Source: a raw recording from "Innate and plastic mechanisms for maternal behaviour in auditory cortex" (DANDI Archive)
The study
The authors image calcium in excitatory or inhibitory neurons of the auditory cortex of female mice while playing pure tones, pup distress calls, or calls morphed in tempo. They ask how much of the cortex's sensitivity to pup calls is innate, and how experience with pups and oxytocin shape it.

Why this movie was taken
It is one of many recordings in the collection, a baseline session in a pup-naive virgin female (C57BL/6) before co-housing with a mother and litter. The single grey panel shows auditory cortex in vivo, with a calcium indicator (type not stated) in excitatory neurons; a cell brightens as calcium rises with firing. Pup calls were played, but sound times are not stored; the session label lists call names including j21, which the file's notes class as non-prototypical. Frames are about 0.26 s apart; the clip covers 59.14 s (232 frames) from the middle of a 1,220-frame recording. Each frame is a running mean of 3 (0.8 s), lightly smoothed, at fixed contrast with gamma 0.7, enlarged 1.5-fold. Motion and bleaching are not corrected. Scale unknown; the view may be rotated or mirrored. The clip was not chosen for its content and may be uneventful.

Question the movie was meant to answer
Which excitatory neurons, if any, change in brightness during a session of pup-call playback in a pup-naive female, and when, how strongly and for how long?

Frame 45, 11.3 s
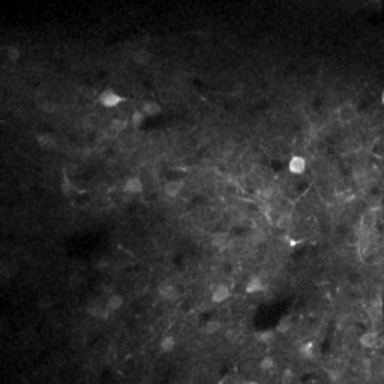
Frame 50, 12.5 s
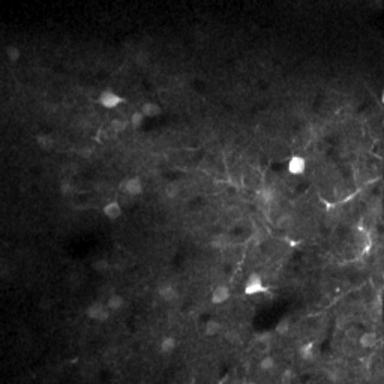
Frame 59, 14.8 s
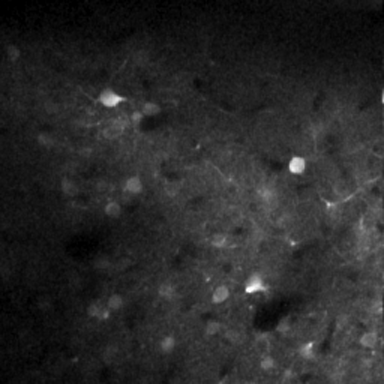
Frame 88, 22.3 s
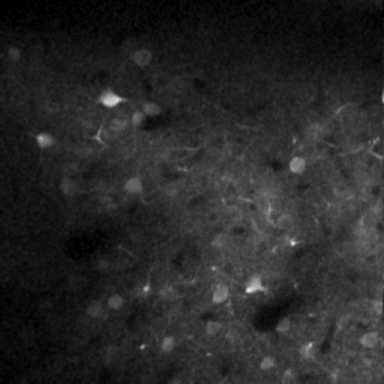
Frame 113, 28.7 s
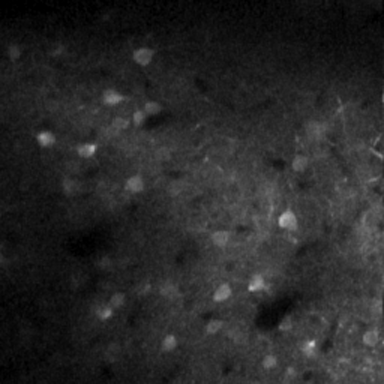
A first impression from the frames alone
Perivascular neurites light in a second series, about 6 s after each population episode. Frames: clusters of puncta and processes beside or beyond the probable vessel appear near 7-8.7, 17.4-18.4, 29.2-30.7, 38.1-41, 49.4-50.7 and 58.6-59.1 s. Each follows a population onset by about 6-7 s and precedes the next by a few seconds. Several coincide with tissue shifts (18, 29, 49-50 s) or with sharpening of the patch edge (38-41 s). Known: neurovascular responses lag neural activity by seconds, and vasomotion runs near 0.1 Hz. Inference: either a distinct set of processes fires in another phase, possibly to another stimulus, or vessel or body movement cyclically changes which neurites are in focus. Other puncta there light outside this phase (2-3, 27, 45-47 s), so the locking is imperfect.

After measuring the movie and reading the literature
Scattered nerve branches light between larger cortical bursts
In one minute of mouse auditory cortex, thin nerve branches in one corner of the view lit up about six seconds after 5 of 6 larger brightenings elsewhere, but mostly different branches took part each time, many were not beside the vessel, and two other recordings of the same spot gave only a weak hint of the same timing.

What cannot be tested comes first: sound times, a structural channel and a z-stack are absent, and the clip is 232 of 1,220 frames. An onset-only lag test (p=0.29) and a family-wise tile test (p=0.31) came out against the lag.

Thin processes and points in the lower right do light in bouts, peaking at 8.4, 17.4, 30.5, 39.4 and 50.4 s. Five of six central peaks are followed by such a bout 5-8 s later, against 1.5 by chance. Continuous traces give r=0.63 at 6.4 s, p about 0.01. The region and window were chosen after looking, so these numbers are optimistic. In two other recordings of the same field the counts are 3 of 5 and 1 of 3, neither significant; pooled at the fixed lag r is 0.22-0.27, p=0.05-0.08. That is a hint, not a repeat.

'Perivascular' and 'series' are too strong. Activity is densest within 10 px of the dark patch in 2 of 6 windows. Overlap between windows is 0-0.29; 13 of 63 sites join two or more, above a shuffled 5.5 but in windows picked as busy.

Focus change is weakened, not excluded. Shifts above 1 px overlap or precede 3 of 5 complete bouts, and the texture correlation dips in all 5. But simulated blur or replacement of 20% of the texture cuts the texture slope to below 0.9, whereas the bouts average 0.996-1.124; dark holes keep their contrast, though that measure is weak. The patch edge 'sharpens' at 38-41 s because a branch lights along it. The fifth bout may be partly motion, and in one other recording motion leads activity by 6.4 s. Patch width shows no consistent change.

Processing does not easily make this. A 3-frame running mean spreads light over 0.8 s, too short for a 6.4 s lag; it does blur the kinetics. Uncorrected motion could contribute. The excerpt could: five cycles from an unselected minute can look phase-locked by chance.

The best reading, inferred, is sparse calcium activity in mostly changing neurites. The nearest paper opened shows changing ensembles of cell bodies in auditory cortex. What remains new is one unreplicated lag. The source paper could not be opened.

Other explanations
1. Focus change by vessel or body movement (about 13% as main cause). For: shifts above 1 px overlap or precede 3 of 5 complete waves (17.9-18.4, 28.4-30.0, 48.1-49.7 s); texture minima coincide with all 5; in rec_15980698 motion precedes lower-right activity by 6.4 s (r=0.57, p=0.007). Against: no shift above 1 px in waves 1 and 4; wave 2 starts at 16.5 s, before its shift; in the main clip motion and activity have r=0.09 at zero lag and a maximum of 0.49 only with motion 9.7 s later (p=0.033); slopes do not fall as in the control. The sharpening at 38-41 s is a branch lighting on the patch rim. The dark streak's upper part fades to about 0.1 of normal then while its lower part stays about 1.0, which fits a lit process crossing it. Wave 5 may be partly motion.
2. Vasomotion or neurovascular lag (about 3%). For: cycle near 0.095 Hz; width is a little low, about 26 px, around 38-40 s. Against: width 27.8, SD 1.1 px, without a consistent change across waves; area versus puncta r at most 0.34, p=0.08 by a poor null.
3. A second group driven by another call or sound offset (about 9%). For: 5 of 6 lag, weak pooled hint, folding at 10.24 s p=0.02-0.04 in this clip. Against: mostly changing membership; no convincing fold in the other two clips (rec_15980703 lower-right p=0.05 but negative explained variance); rec_15980703 has its best lagged tile at 9.7 s; sound times missing.

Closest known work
Nearest: PMC12685297 (opened): repeats of the same sound activate differing small ensembles in mouse auditory cortex. Same: changing sparse membership. Differs: cell bodies, known sound times, no late phase. Left as new: only an unreplicated 6.4 s lag of one corner's neurites in one clip.
PMC7318612 (opened): z-motion changes brightness of small structures; dye-filled vessels as marker. Same: the focus rival. Differs: it has a structural channel.
PMC11023696 (opened): spontaneous and entrained vasomotion seen as vessel shadow in awake mice. Differs: vessels, not neurites.
PMC9233502 (opened in part): L2/3 dendritic calcium in auditory cortex under urethane; no phase relation.
PMC8387235 (opened): maternal plasticity by photometry and single units; no neurite timing.
PMC8057817, PMC13725235 (listing only): offset responses with known sound times.
PMC13543906 (listing only): calcium in cholinergic varicosities around arterioles; here the label is excitatory neurons.

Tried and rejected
Circular-shift nulls realign a quasi-periodic trace; both their p of 0.1-0.2 and a restricted-lag p of 0.000 were set aside for phase randomisation. Patch area and edge gradient follow nearby brightness and lit branches. Rise/decay asymmetry was inconclusive. I suspected a focus change at 39 s from the fading streak; a check made it unlikely. Folding at 40 frames did not carry over convincingly. Blur alone leaves texture correlation almost unchanged, so the correlation by itself is not evidence against defocus; the slope is.

